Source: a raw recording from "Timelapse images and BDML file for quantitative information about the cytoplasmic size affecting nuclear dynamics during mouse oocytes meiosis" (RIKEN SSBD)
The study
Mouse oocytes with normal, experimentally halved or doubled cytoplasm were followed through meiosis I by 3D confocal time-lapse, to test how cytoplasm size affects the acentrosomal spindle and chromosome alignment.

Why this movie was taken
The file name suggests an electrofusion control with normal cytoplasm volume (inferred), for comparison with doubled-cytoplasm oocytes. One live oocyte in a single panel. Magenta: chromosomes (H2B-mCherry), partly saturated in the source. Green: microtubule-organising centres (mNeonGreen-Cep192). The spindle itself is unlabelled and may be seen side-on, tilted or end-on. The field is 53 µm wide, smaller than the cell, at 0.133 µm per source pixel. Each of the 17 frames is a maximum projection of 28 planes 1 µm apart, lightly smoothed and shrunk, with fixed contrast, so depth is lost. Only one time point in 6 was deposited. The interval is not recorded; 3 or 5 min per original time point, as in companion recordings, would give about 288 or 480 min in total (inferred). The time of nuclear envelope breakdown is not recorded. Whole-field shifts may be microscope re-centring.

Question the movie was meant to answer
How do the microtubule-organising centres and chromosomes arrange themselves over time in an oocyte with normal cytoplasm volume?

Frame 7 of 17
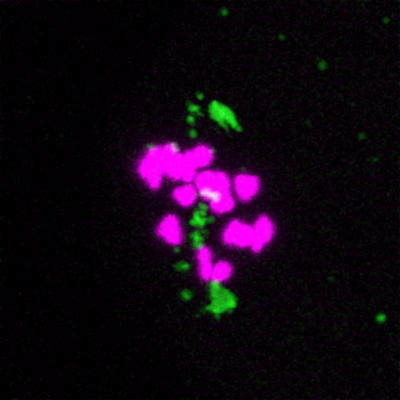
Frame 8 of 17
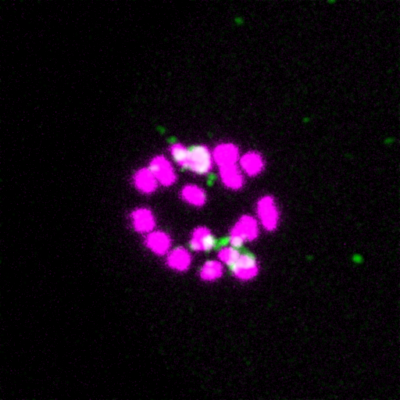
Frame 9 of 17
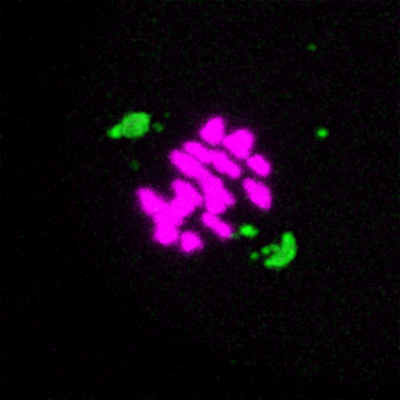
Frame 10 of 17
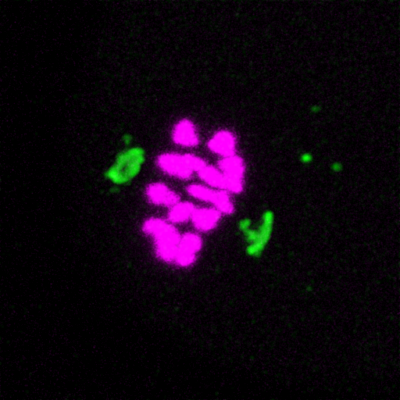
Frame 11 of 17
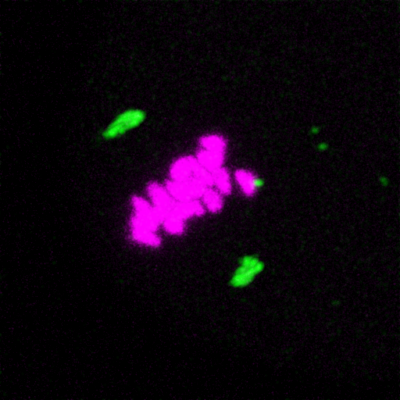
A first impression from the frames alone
One bright cytoplasmic MTOC may be captured through a chromosome and then carried to the pole. Seen: a bright isolated Cep192 focus lies well away from the chromosomes in frame 7, roughly 18 µm by eye. It is nearer in frame 8 and about 7-8 µm away in frames 9-10. In frame 11 no equally bright free focus remains, and one now sits on the outer side of the lagging bivalent. In frame 12 two foci lie between the band and the nearer pole, and in frame 13 that pole has a granular tail. Inference: these sightings could be one MTOC approaching, docking at the bivalent and moving poleward. The contact in frame 11 would then be a step in capture rather than chance overlap. Established knowledge: mouse oocytes hold cytoplasmic MTOCs that can join the spindle, but entry through an unaligned chromosome would be a specific and testable path. Identity between frames is not proven.

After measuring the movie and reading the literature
A stray spindle organiser may dock beside a chromosome
In one mouse egg cell, a stray microtubule-organising spot seems to drift in from the cytoplasm, line up once with the outer end of an out-of-place chromosome pair and then turn up near a spindle pole, but the movie is flat and too sparse to show that the spot touched the chromosome or used it as a way in.

The decisive test cannot be run: these are maximum projections, so whether the focus and the bivalent share a depth in frame 11 is unknown, and 5 of 6 time points are missing. Projection alone could produce the contact, and sparse sampling could join different objects into one path. Neither microtubules nor kinetochores are labelled. The whole sequence is demonstrated in 0 of 5 movies; it is a single candidate in one normal-volume oocyte.

Mouse oocytes build the first meiotic spindle from many acentriolar MTOCs, and some remain free in the cytoplasm (PMC4319955). The sightings themselves hold up. One bright focus lies 17.2, 10.7, 7.2 and 7.3 µm from the nearest chromosome in frames 7-10 and at the outer tip of the outlying bivalent in frame 11. Its flux is 12.2k, 12.3k and 12.9k in frames 9-11, at least twice that of other clearly free foci, so one object over those frames is likely. In frame 12 a focus of 10.1k, with a fainter companion, is 4.5 µm from the near pole's centroid; in frame 13 a bead of 9.0k is 4.3 µm from it. Merging is not seen.

Several measurements go against a continuous path: flux jumps 45% between frames 8 and 9 and falls 22% between 11 and 12; frame 14 has another free focus of matching flux; and another faint focus overlaps a chromosome in frame 13. Within the part of the observed step range that faces the chromosomes, 28% of the area is near a chromosome.

The other movies, all doubled-cytoplasm, show both routes. In L14 one ring-shaped MTOC comes to an outer bivalent and stays within 2 µm of a chromosome edge in frames 35-40, overlapping magenta by at least 20% in 4 of 6 frames. It then lies among the chromosomes and was not followed to a pole; its flux also dips just before contact. In L5 two foci pass peripheral chromosomes and reach pole clusters by eye. Against a required chromosome gate, at least two tracked foci in L14 approach a pole MTOC about 12 µm or more from chromosomes.

The best account is recruitment of a cytoplasmic MTOC at the spindle's side and poleward sorting, with the bivalent incidental (about 50%); unrelated objects are next (about 30%); causal docking is about 15%. The nearest paper opened, PMC4501430, already reports recruitment from the cytoplasm and dynein-dependent movement. What remains new is only the idea that a bivalent can be an entry site. The probable source paper (Kyogoku and Kitajima 2017) could not be read. Depth data for L14, frames 30-45, would be the quickest test.

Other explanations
1. Different objects, so no route at all: about 30%. The frame-11 focus, or the frame-12 foci, may be spindle or pole fragments. For: frame 9 has a fragment by the chromosomes near that pole; frame 14 has another bright free focus; 45% flux jump between frames 8 and 9, 22% drop between 11 and 12. Against: the frame-10 focus has no other visible successor, and near-pole flux does not fall in frame 12.
2. Capture through the bivalent (chromosome causal): about 15%. For: position at the outer tip in frame 11. In L14 a ring MTOC is 0.4, 1.0, 0, 0.1, 1.9 and 0 µm from the nearest chromosome edge in frames 35-40. Against: its disc overlaps magenta by at least 20% in only 4 of 6 of those frames; the measure is to any chromosome, not one identified bivalent; its approach is not steady (6.2, 3.8, 5.6, 4.1, 2.2 µm in frames 30-34); its measured flux dips to 7.0k in frame 34 just before contact, against 25-30k in most other frames; it moves in among the chromosomes rather than to a pole. Direct approaches exist in at least 2 tracked cases.
3. Overlap in depth without contact in frame 11, which is compatible with the best explanation and with rival 1, so not given a separate share. The share of area within 0.6 µm of a chromosome is 1.3% for a disc of the observed step, 7% for a ring at that step and 28% for the part of the ring facing the chromosomes. In the other movies 62 of 319 bright isolated focus sightings lie that close in projection (20/99, 30/113, 0/36, 12/71; repeated sightings and spindle-internal foci included).
4. Noise or bleed-through: under 2%; green and magenta peaks are displaced. Remainder: other causes.

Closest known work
Nearest: PMC4501430 (opened at selected passages), Clift and Schuh 2015: during spindle assembly unconverted Cep192 appears at MTOCs, presumably by turnover and merging with MTOCs recruited from the cytoplasm; cytoplasmic MTOCs move in a dynein-dependent way. Same: recruitment of cytoplasmic Cep192 MTOCs. Differs: the passages describe no entry at a bivalent. What is left as new is only a hypothesis, that a peripheral bivalent can be the entry site; recruitment and poleward sorting are not new.
PMC4319955 (opened at passages): control oocytes contain several cytoplasmic MTOCs not associated with the spindle. Differs: no tracking through a chromosome in the passages read.
PMC5797964 (opened at passages): aMTOC sorting to the poles is long and progressive. Differs: spindle MTOCs, no docking.
PMC6063951 (opened at passages): Cep192-GFP MTOCs tracked from cortex to centre around NEBD. Differs: much earlier stage.
PMC7253481 (opened at passages): kinetochores promote spindle bipolarization. Differs: no MTOC docking in the passages read.

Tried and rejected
Tests the claim needs: (a) depth coincidence in frame 11, not possible on maximum projections; (b) identity at full time resolution, not possible, 5 of 6 time points undeposited; (c) microtubule and kinetochore labels, absent; (d) a rotation or shuffle null for contact in the other movies, and a full count of routes, not run within the call limit. The call-38 fraction is not a clean null.
Flux alone as identity: rejected (matching frame-14 focus). Near-pole flux rise as proof of merging: rejected (31k rise from frame 12 to 13 exceeds the foci and depends on orientation). Automated tracks: used to choose events; the tracker mixes spindle fragments with free foci. A small L14 focus (frames 29-34) ended 2.1 µm from a chromosome and 1.0 µm from an MTOC, so it favours neither route. L10's large MTOC on an outer bivalent (frames 16-19) was not counted: already beside it in frame 10 and may be a forming pole. Corrected from the first draft: the L14 ring does not 'mostly overlap' one bivalent.

